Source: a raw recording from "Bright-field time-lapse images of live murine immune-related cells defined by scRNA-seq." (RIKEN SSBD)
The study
The depositors filmed single live mouse cells in bright field, isolated each with an automated cell picker and assigned its type by single-cell RNA sequencing. One set covers three cell lines (T cell, leukemia, hematopoietic progenitor); the other covers primary CD4+ T, CD8+ T and B cells from blood.

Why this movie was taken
It is one of many recordings in a collection that pairs label-free images with a sequencing-defined cell type; it was not chosen for any event. It is centred on one cell typed as the T cell line, from the three-line set, apparently imaged as a mixture (inferred from the file name). Greyscale transmitted light, Nikon Ti2-E, 20x objective, one focal plane; brightness is optical contrast and depends on focus, not a reporter. 30 frames, 1 min apart, 0 to 29 min. The crop is 32 x 32 µm, enlarged 4x (0.08 µm per pixel shown; original 0.32), so fine detail is limited. It appears re-centred on the cell in each frame, so travel cannot be read. Contrast is fixed; no frames were dropped or averaged. No treatment or control is recorded; medium, temperature and substrate are unknown.

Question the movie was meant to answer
What do the outline, size and internal bright-field texture of this cell look like, and do they change over 29 min?

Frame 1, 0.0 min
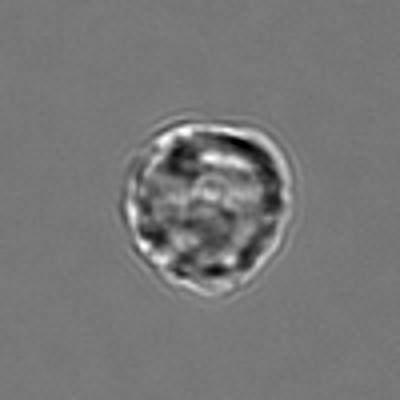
This is a single mouse cell that RNA sequencing later typed as the T cell line, a proliferating relative of the lymphocyte. A lymphoid cell like this typically carries a large nucleus within a fairly thin shell of cytoplasm holding mitochondria, vesicles and the centrosome. Beneath its membrane, an actomyosin cortex pulls inward against internal pressure. With little adhesion the cortex rounds the cell up; where it weakens or actin polymerises locally, the membrane can bleb or ruffle. The recording asks how stable this architecture is over 29 minutes without a label or known stimulus.

At the start the cell is rounded and intact, about 13 to 14 µm across, larger than a typical resting blood lymphocyte and in keeping with a growing line. Its outline is slightly angular, with a blunt bulge on one side and an uneven margin on another, so cortical tension is probably not uniform. No long protrusion or trailing uropod shows that it is polarised for crawling. The interior is coarse, with the strongest contrast near the periphery, probably organelle-rich cytoplasm around a paler nuclear region, although no nuclear envelope can be traced with confidence. Contrast depends on focus, so individual spots cannot be named as organelles. Nothing here indicates division or death.

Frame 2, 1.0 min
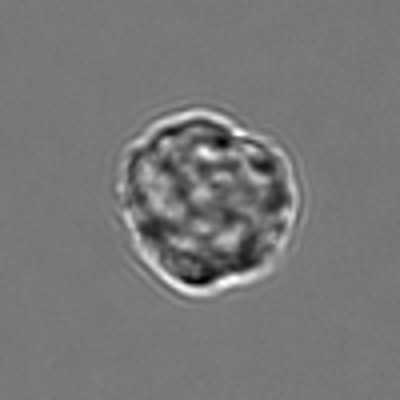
The cell is changing its surface shape on a scale of a minute or less, so its cortex is evidently active rather than a fixed shell. One side, smoothly curved before, now carries a broad, low lobe set off from the neighbouring shoulder by a sharp notch. Across the cell, a shallow hollow lies beside the blunt bulge noted earlier, which persists. A plausible cause is uneven actomyosin contraction, with tighter cortex drawing in at the indentations while pressure pushes softer stretches outward. Blebs in other cells can grow within tens of seconds, but this lobe is wide and lacks a distinctly clear interior, so a ruffle or general cortical deformation fits at least as well.

The interior pattern has also rearranged almost everywhere, with finer mottling replacing the long peripheral bands. Organelle movement may contribute, but a loosely attached cell could have rolled or shifted in focus, presenting a different profile. The slight increase in apparent width is therefore not evidence of swelling.

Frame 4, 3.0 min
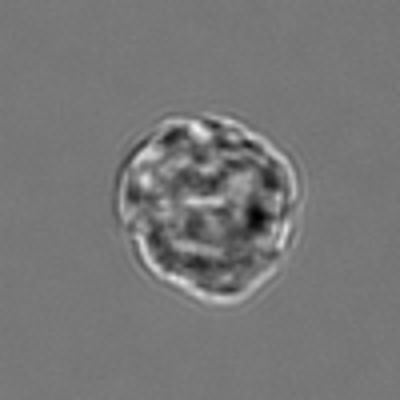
The cell keeps remodelling its surface without changing its overall size, so these look like short-lived local deformations around a steady volume rather than growth or spreading. The lobe and sharp notch from 1 min were gone a minute later, when the cell had a smoother, slightly faceted outline with blunt corners. By 3 min small steps and shallow dents interrupt its flanks, and one end is bluntly rounded. Local actomyosin tension that builds and relaxes within a minute or so would explain this, although rolling could also carry a feature out of profile.

The interior again differs from minute to minute. A compact bright spot dominates at 2 min but cannot be followed with confidence, and two short bright bars and a dense dark patch stand out at 3 min. Such wholesale change favours rotation or a focus shift on top of organelle movement. The paired bars, seen in only one frame, are not evidence of separating chromosomes.

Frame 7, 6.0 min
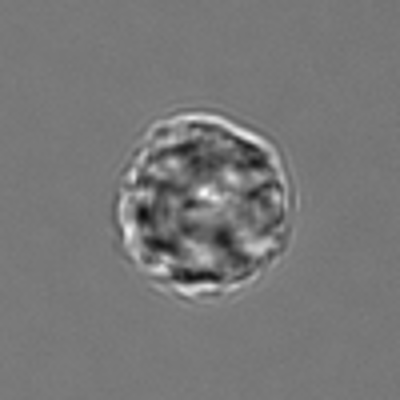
The cell keeps reshaping its cortex locally while staying rounded, with no front or rear that lasts, so it is active at its surface without committing to polarised crawling. The blunt end seen at 3 min is broken by small steps at 4 min, then becomes a broad, smooth arc at 5 min. By 6 min that arc is uneven again, the opposite shoulder is slightly flattened, and a low, narrow bulge lies beside it. Transient differences in cortical tension, or small ruffles, would fit, but a loosely held cell turning between frames could present the same sequence. Its width stays near 13 to 14 µm, and the small decrease at 6 min is within the scatter expected from tilt and focus.

The paired internal bars do not persist: at most one similar bar remains at 4 min, and neither can be recognised by 5 min, which weakens a chromosome reading further. The bright spots at 4 and 6 min cannot be linked as one organelle.

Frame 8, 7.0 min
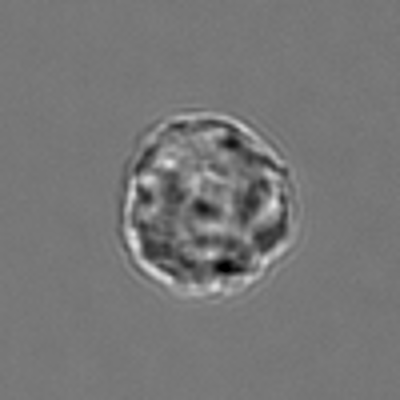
The cell's active cortex seems to have shifted its irregularity from one flank to the other while the cell stays rounded. The flank that was stepped and double-edged at 6 min is now a smooth, continuous arc. Across the cell, the flattened shoulder persists as a longer, straighter facet ending in a small corner. Beyond that corner the margin bulges as a low, broad lobe, bounded on its other side by a shallow hollow. Taut actomyosin along the facet and hollow, with pressure pushing out the softer stretch between them, would produce this shape. The lobe contains dark and bright texture rather than clear cytoplasm, so a fresh bleb is less likely than a broader deformation. Because the shoulder carries over, some deformations outlast a minute, though rolling could still contribute.

Overall size is essentially unchanged, arguing against swelling or shrinkage. The central bright spot has gone and the dark patches are rearranged, but none can be tracked as an organelle.

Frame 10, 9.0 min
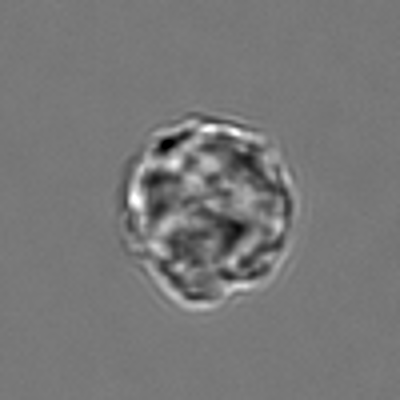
The cell first rounds up, then deforms its surface in several places at once, so its cortex seems to alternate between more even and less even tension. At 8 min the straight facet and side lobe have relaxed into a nearly continuous curve, with only a small dent at one end. The facet was therefore short-lived, lasting a minute or two.

By 9 min that end projects as a blunt lobe beside a notch, a thin, faint flap lies outside the main margin on one flank, and the opposite end is angular, with a dark pocket beneath its raised edge. The flap and pocket look like membrane lifted or folded away from the cell body, probably small ruffles or shallow blebs, though a vacuole or overlapping edges could mimic the pocket. Rolling or refocusing may have brought some of these into profile, since the interior is rearranged too.

The cell looks slightly longer, but without clear swelling or a sustained front.

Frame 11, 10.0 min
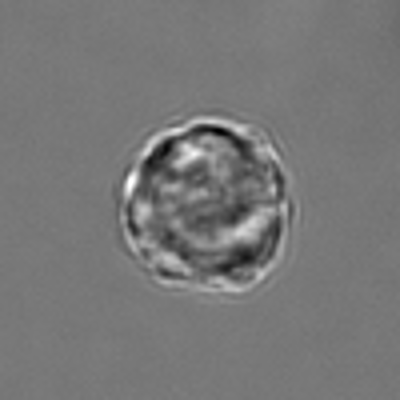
The cell pulls back most of the surface it had pushed out and returns to a compact, rounded form, so the 9 min deformation was another brief excursion rather than the start of polarisation. The blunt lobe and notch at one end are replaced by a low, nearly flat margin, and the cell shortens from about 15 to 14 µm while its width hardly changes. The thin flank flap is no longer distinct. At the opposite end, the isolated dark pocket gives way to dark bands beneath a low, smooth bulge, which fits a transient fold better than a lasting vacuole, though a focus change could also disguise a vacuole. Renewed actomyosin tension probably drew these stretches in, unless the cell simply turned.

Inside, a broad, finely textured central region is now partly bordered by a curved bright band and coarser peripheral material. This may be the nucleus with organelle-rich cytoplasm around it, but one focal plane cannot confirm that.

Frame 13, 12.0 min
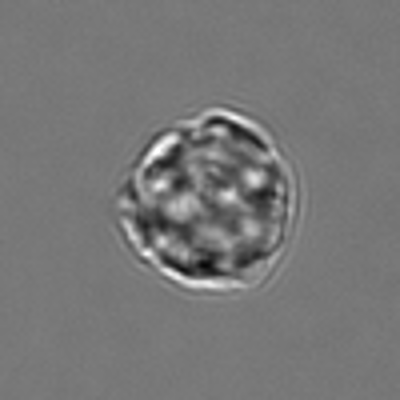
The cell smooths and then deforms again. At 11 min most of its margin is a continuous curve with a straight facet on one flank, and only a small nick interrupts the opposite side. By 12 min a sharp step separates a raised shoulder from that faceted flank, and farther along a small pointed flap projects beyond a curved inner edge.

At the opposite end, a thin, nearly featureless wedge lies between the textured interior and a faint outer margin. Because organelles seem excluded from it, this is a better candidate for a shallow bleb or thin ruffle than the earlier textured lobes. Pressure could have pushed membrane off a weakened cortex, or actin could have extended a sheet; a tilted edge could look similar.

The cell stays about 14 µm across, so there is no sign of swelling. The curved band seen at 10 min shrinks to a short bar and then disappears among scattered bright spots, so the tentative nuclear boundary gains no support. Rotation or refocusing probably contributes.

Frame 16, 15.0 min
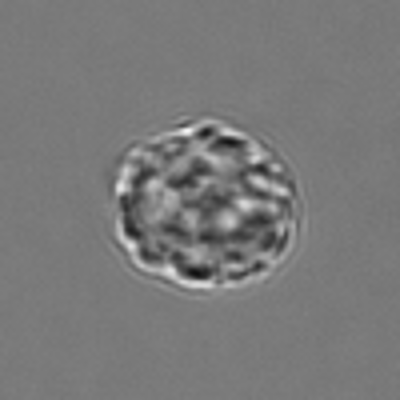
The cell takes back its larger surface projections, then breaks its margin into many small undulations, so cortical activity seems to shift from a few broad deformations to finer ones. By 13 min the pointed flap and the clear wedge are gone and most of the outline is rounded, though the margin near the former wedge is uneven. Loss within a minute fits a retracting bleb or a ruffle folding back, but equally a tilted edge leaving profile, so the wedge's identity stays open. At 14 min a small corner interrupts one flank; by 15 min that flank is smoother, while shallow scallops and a low peak mark the margin elsewhere.

Small dark patches sit behind many of the scallops at 15 min. These may be shallow folds holding spare membrane, or peripheral organelles brought into focus. The cell is now slightly oval, about 14 by 13 µm, within the earlier scatter, so nothing here shows swelling, shrinkage or polarisation.

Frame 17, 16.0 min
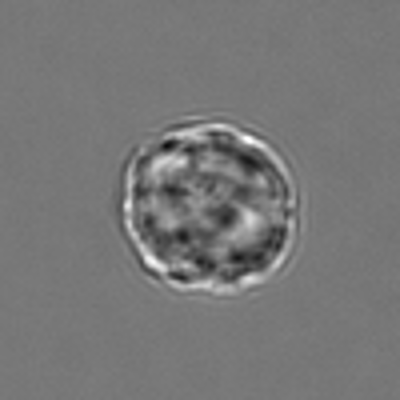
The cell evens out its surface again, so the fine scalloping of 15 min was as short-lived as the larger lobes before it. The low peak has flattened and both flanks are now nearly continuous arcs. The cell goes from slightly oval to almost circular, about 13.5 to 14 µm each way. A more uniform actomyosin tension would draw the margin in like this, although a turn or refocus could also present a smoother profile.

Smoothing is incomplete: a small step interrupts one shoulder, and shallow undulations with a dark pocket remain at the opposite end. Along the smoothed flanks, most of the dark patches that sat behind the scallops are gone too. That fits shallow membrane folds somewhat better than lasting organelles, but does not settle it.

Inside, coarse dark patches ring a finer, greyer centre, loosely recalling the possible nuclear region at 10 min, still without a traceable envelope.

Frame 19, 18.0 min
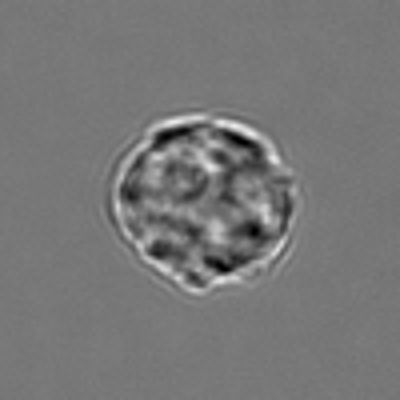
The cell breaks its brief smooth phase and deforms again in several places, so the evenness at 16 min was a pause in cortical activity. At 17 min it becomes faceted, with two straight flanks meeting a blunt side corner and small scallops over dark patches at one end. By 18 min that end carries a broad, low cap with a step at each side and two dark crescents beneath its edge. The cap may be several shallow folds or blebs that have merged, with pressure lifting membrane where the cortex is weaker. The opposite end now forms a blunt peak beside a thin, faint flap, probably a small ruffle. Rolling could have brought some of this into profile.

The cell is about 14 µm across, still within its earlier range. A wavy bright line crosses the interior at 17 min and is gone a minute later, when a small ring about 3 to 4 µm wide appears. It could be a vacuole or nucleolus, or overlapping texture, but one frame cannot tell.

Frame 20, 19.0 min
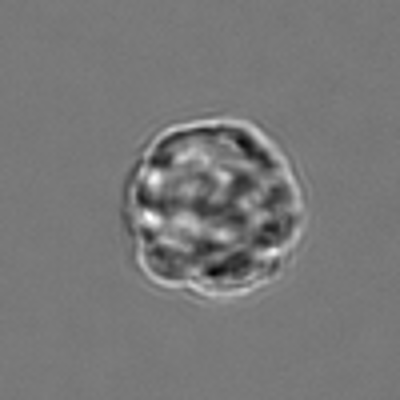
The cell redistributes its surface deformation again: the broad cap settles while the opposite end bulges out, so cortical activity has moved rather than stopped. The cap's side steps have nearly gone, leaving a blunt arc and a long, straight facet on one shoulder. One of the two dark crescents thins and the other persists in altered form under the facet, which fits a raised fold being drawn flat by actomyosin tension.

At the other end, two low, rounded lobes meeting at a notch replace the blunt peak and faint flap. One lobe holds textured cytoplasm. Its neighbour has a doubled edge, perhaps the earlier flap broadened or membrane lifted off the cell body. Part of the coarse interior pattern keeps its place from 18 min, with no turn in the image plane, so the lobes are more likely a real change of outline than a rolled profile, although a slight tilt remains possible. The notch is too shallow and off-centre to suggest a cleavage furrow.

The cell remains about 14 µm across. The small ring is no longer distinct; only vague mottling lies near its former place, so a stable vacuole or nucleolus gains no support.

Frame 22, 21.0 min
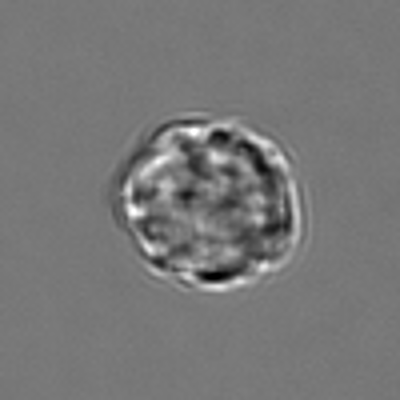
The cell draws its two rounded lobes back by 20 min, then lifts thin margins elsewhere, so its surface deformation is redistributed again. The notch gives way to a straighter facet and small peak, while the smooth arc opposite breaks into a dent and shoulder. By 21 min a low bulge stands at that dented end, one flank has a doubled edge, and a faint outer margin lies beyond a bright oblique band on the other. Shallow folds, ruffles or small blebs over an unevenly tense actomyosin cortex would fit.

Rolling gains some support for the first of these minutes: between 19 and 20 min the coarse interior pattern matches best if the cell turns by about 25° in the image plane, and a dark bar beneath the rim shifts the same way. The match is partial, and no turn fits only somewhat worse. From 20 to 21 min a dark crescent and a bright bar near the rim seem to shift back by roughly 30°, but the interior and the rest of the rim do not follow, so these look like local changes rather than whole-cell turning.

The cell stays about 14 µm across, and its finer, greyer centre still shows no traceable nuclear envelope.

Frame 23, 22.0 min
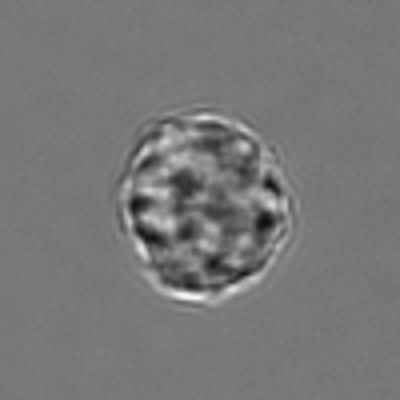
The cell draws most of its low bulge and raised flank margin back in and lifts its surface on another side, so its cortical activity is redistributed once more. The bulge has settled into a broader arc, and at the opposite end a long straight facet now meets a small peak, as if actomyosin tension had pulled that stretch taut. The faint outer margin and oblique bright band seen at 21 min are largely gone. On the flank across from them, a pale, shallow lobe lies outside a curved inner edge, with a dark pocket at one end; this may be a fold or shallow bleb, though overlapping edges could look similar.

The strong dark crescent cannot be matched to any one patch now, so a lasting vacuole is not supported. Coarse mottling has replaced the finer centre, which suggests a focus or orientation change. The cell is slightly oval, about 15 by 13.5 µm, too brief a change to indicate swelling or polarisation.

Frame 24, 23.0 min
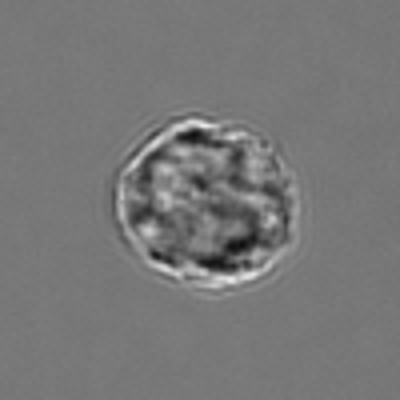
The cell shortens along one axis and widens along the other, so its projected shape has changed without a clear change in size. The slight elongation at 22 min is reversed: the former long dimension falls from about 15 to 13.5 µm while the perpendicular one grows to about 14 to 14.5 µm, so nothing here shows an axis that is being held for crawling. Redistributed actomyosin tension could do this, as could an oval cell turning.

The small peak and straight facet at one end give way to a low cap with a partly doubled edge over dark patches, probably a shallow fold. A new long facet opposite looks taut and ends at a step. Beyond the step, the flank that held the pale lobe now has a faint, scalloped margin over a broader pale zone. If this is the same lobe, it has spread, and its fine texture favours a ruffled or tilted edge over a clear bleb.

Inside, finer grey texture returns centrally with dark material near the rim, but still no traceable nuclear envelope.

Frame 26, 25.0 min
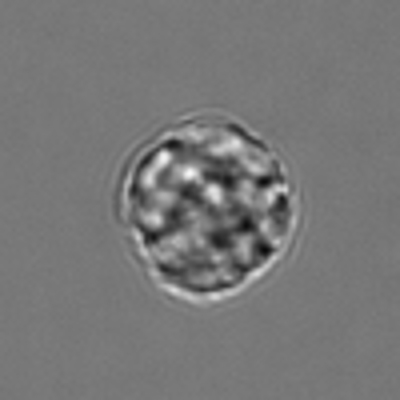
The cell pushes out a blunt side lobe and then draws it back, so its cortex still deforms locally without building a lasting front. At 24 min the faint, scalloped flank seen a minute earlier has become a corner-like bulge set off by a notch, while the flank opposite has a doubled edge. By 25 min the notch and corner have merged into a rounder arc. Pressure against a softer stretch of cortex, followed by actomyosin tightening, would explain this, although a turn of the cell could carry the lobe out of profile.

The surface is not fully smooth: a thin, raised margin ends at a sharp step on the opposite flank, and a low, faint-edged cap with a dark crescent at one side covers one end. These are probably shallow folds or ruffles.

The cell remains about 14 to 14.5 µm across. A small ring near the lobe at 24 min is gone by 25 min, when coarse bright and dark mottling fills the interior, so a lasting vacuole is again unsupported and refocusing or rotation is likely.

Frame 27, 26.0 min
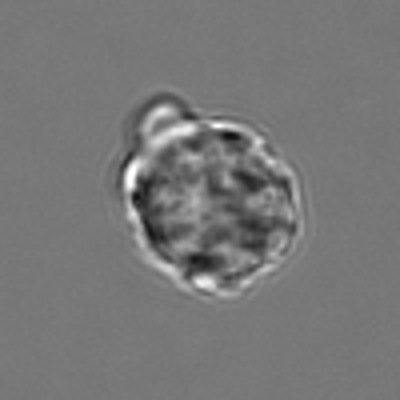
The cell now appears to push out a discrete, rounded bleb, the clearest protrusion so far and unlike the earlier broad lobes and thin flaps. It stands about 2 µm beyond the margin and is roughly 4 to 5 µm wide, where the capped end seen at 25 min meets the flank with the thin raised edge. Its interior is smooth, without the body's coarse texture, and a bright curved band continues across its base. This is what one expects if pressure tears membrane off the cortex, or through a gap in it, and cytosol fills the dome while organelles stay behind. In other cells, such blebs expand for only about 10 to 30 s (PMC4632591), so arising between two frames is plausible. A drifting vesicle or fragment touching the cell could look similar.

The body remains about 14 µm across, so one bleb is not evidence of death or swelling. Its interior is finer and greyer, with heavier edge contrast, suggesting a focus shift that may exaggerate the bleb's rim.

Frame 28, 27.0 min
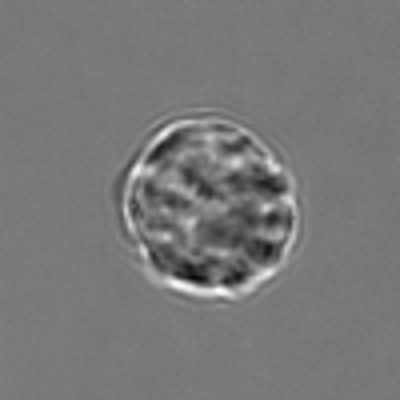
The cell no longer shows the rounded bleb, so this protrusion lasted less than two minutes, from after 25 min to before 27 min. Where it stood, the margin is now a continuous, slightly flattened edge with a dark band just inside. In other cells, actin and myosin reassemble beneath a bleb's membrane and pull it back within a minute or two, so retraction is the likeliest reading. The bleb could also have turned above or below the focal plane. A particle that drifted off or a detached bleb is possible too, although no free fragment lies nearby.

On the adjoining flank, a thin, low rim now lies outside a second inner edge, perhaps a shallow fold or residual raised membrane. The body is nearly round, about 13.5 by 14.5 µm, so losing the bleb brought no clear volume change, and nothing suggests progressive blebbing or death. Coarse mottling has returned inside, again consistent with refocusing or rotation.

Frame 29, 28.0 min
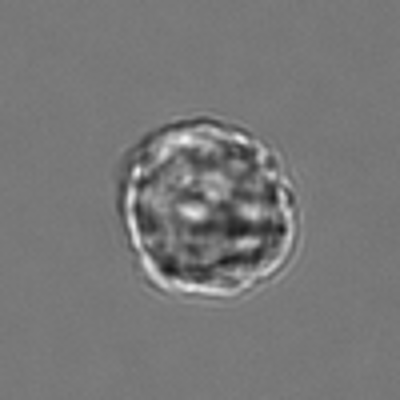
The cell lifts its margin again along the stretch where the bleb apparently stood, but as a broad, shallow fold rather than a dome, so its cortex remains locally deformable there. The flattened edge and dark band seen at 27 min give way to a faint outer margin over a curved bright inner band, with pale material between them. This could be membrane that reattached weakly after the bleb and is lifting again, a low ruffle, or a tilted edge brought into view by rolling or refocusing.

The adjoining flank's second inner edge is gone, leaving a smooth single arc, as if that fold had been drawn flat. Across the cell, the margin becomes finely scalloped, and a small blister under 1 µm high sits outside a bright inner edge, perhaps a tiny bleb.

The body stays about 13.5 by 14 µm, so nothing suggests swelling or escalating blebbing. New bright spots and a dark transverse band cannot be matched to earlier structures.

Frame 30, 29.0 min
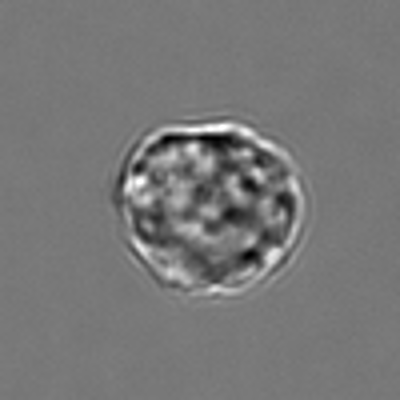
The cell draws its broad, shallow fold flat and ends the recording rounded but faceted, so its cortex is still active at 29 min. The faint outer margin and curved inner band give way to a single taut, slightly dented edge with a strong dark band beneath. This resembles the flattened edge seen after the bleb at 27 min and fits renewed actomyosin tension, although a turn or refocus could also merge the two edges. The small blister and fine scallops on the adjoining side are replaced by a smooth arc, while another flank straightens into a facet ending at a shallow nick.

The cell is about 14.5 by 13.5 µm, within its earlier scatter. Over 29 minutes, therefore, its outline changes repeatedly without sustained swelling, polarisation or visible division. The bright spots and dark transverse band give way to coarse mottling, again with no traceable nucleus; one focal plane cannot separate organelle movement from rotation.

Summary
This lymphoid cell, later typed as the T cell line, probably keeps its rounded form by balancing internal pressure against a contractile actomyosin cortex, with little adhesion to spread it. Within that balance its surface deforms repeatedly. A lobe and notch appear by 1 min and are gone by 2 min; a flank facet lasts from about 6 to 7 min; an end lobe, notch and thin flap arise at 9 min and are mostly drawn in by 10 min. Fine scallops at 15 min smooth by 16 min, a low cap rises at 18 min and settles at 19 min, and activity then moves among flanks. The clearest protrusion, a smooth, bleb-like dome about 2 µm high, is seen only at 26 min. A shallow fold lifts nearby at 28 min and is flat by 29 min. Throughout, the cell stays about 13 to 15 µm across, with no lasting front, visible division or signs of death. Rolling and refocusing probably account for part of the apparent remodelling.

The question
The movie answers this partly. The outline and size are clear: the cell is rounded but irregular, and its contour changes within a minute (smoother at 8 and 16 min; lobed, flapped or blebbed at 9, 18 and 26 min). Its projected diameter shows no sustained trend, although one plane cannot measure volume. One flank has a darker outer fringe almost throughout, possibly from uneven lighting, so faint outer margins there are weaker evidence of folds. The interior is coarse and mottled, often darker near the rim. Most of the pattern changes from frame to frame, but part of it tends to keep its place for one to two minutes, best seen between 18 and 19 min, and little resemblance is left by three. What that texture represents is not answered: no nuclear envelope or organelle can be followed, and rotation, focus and real organelle movement cannot be fully separated. Nor does the rounded, shifting outline mark the type: other cells of the same line share it, but so does a cell of the progenitor line, and this one recording cannot show whether the texture differs.

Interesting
First, the dome at 26 min, absent at 25 and 27 min, could be a true bleb reflecting brief membrane–cortex detachment. In other cells, blebs expand for 10 to 30 s and retract over 1 to 2 min (PMC4632591), which fits. Another cell of the same line also raised a smooth cap over a bright inner band that was gone a minute later. I am moderately sure; a touching vesicle could mimic it. Membrane and F-actin labels imaged every second or two, with and without myosin inhibition, would test this.

Second, the margin near the former bleb is flattened at 27 min, lifts at 28 min and flattens again at 29 min. Weak reattachment could leave that patch prone to lifting. Confidence is low: the dent at 29 min is centred some 25 to 30° around the rim from the bleb, and a turn could bring another patch there. Labelled ezrin and cortical actin in a gently immobilised cell would show whether the same site reopens.

Third, the interior pattern matches best with no turn between 18 and 19 min, then with a turn of about 25° between 19 and 20 min, suggesting that the cell rests in one orientation and occasionally rolls. Confidence is low to moderate, because each match is partial. Fast z-stacks with a nuclear dye and sparse surface beads would separate rotation from cortical remodelling, and show how much texture change reflects orientation rather than cell state.

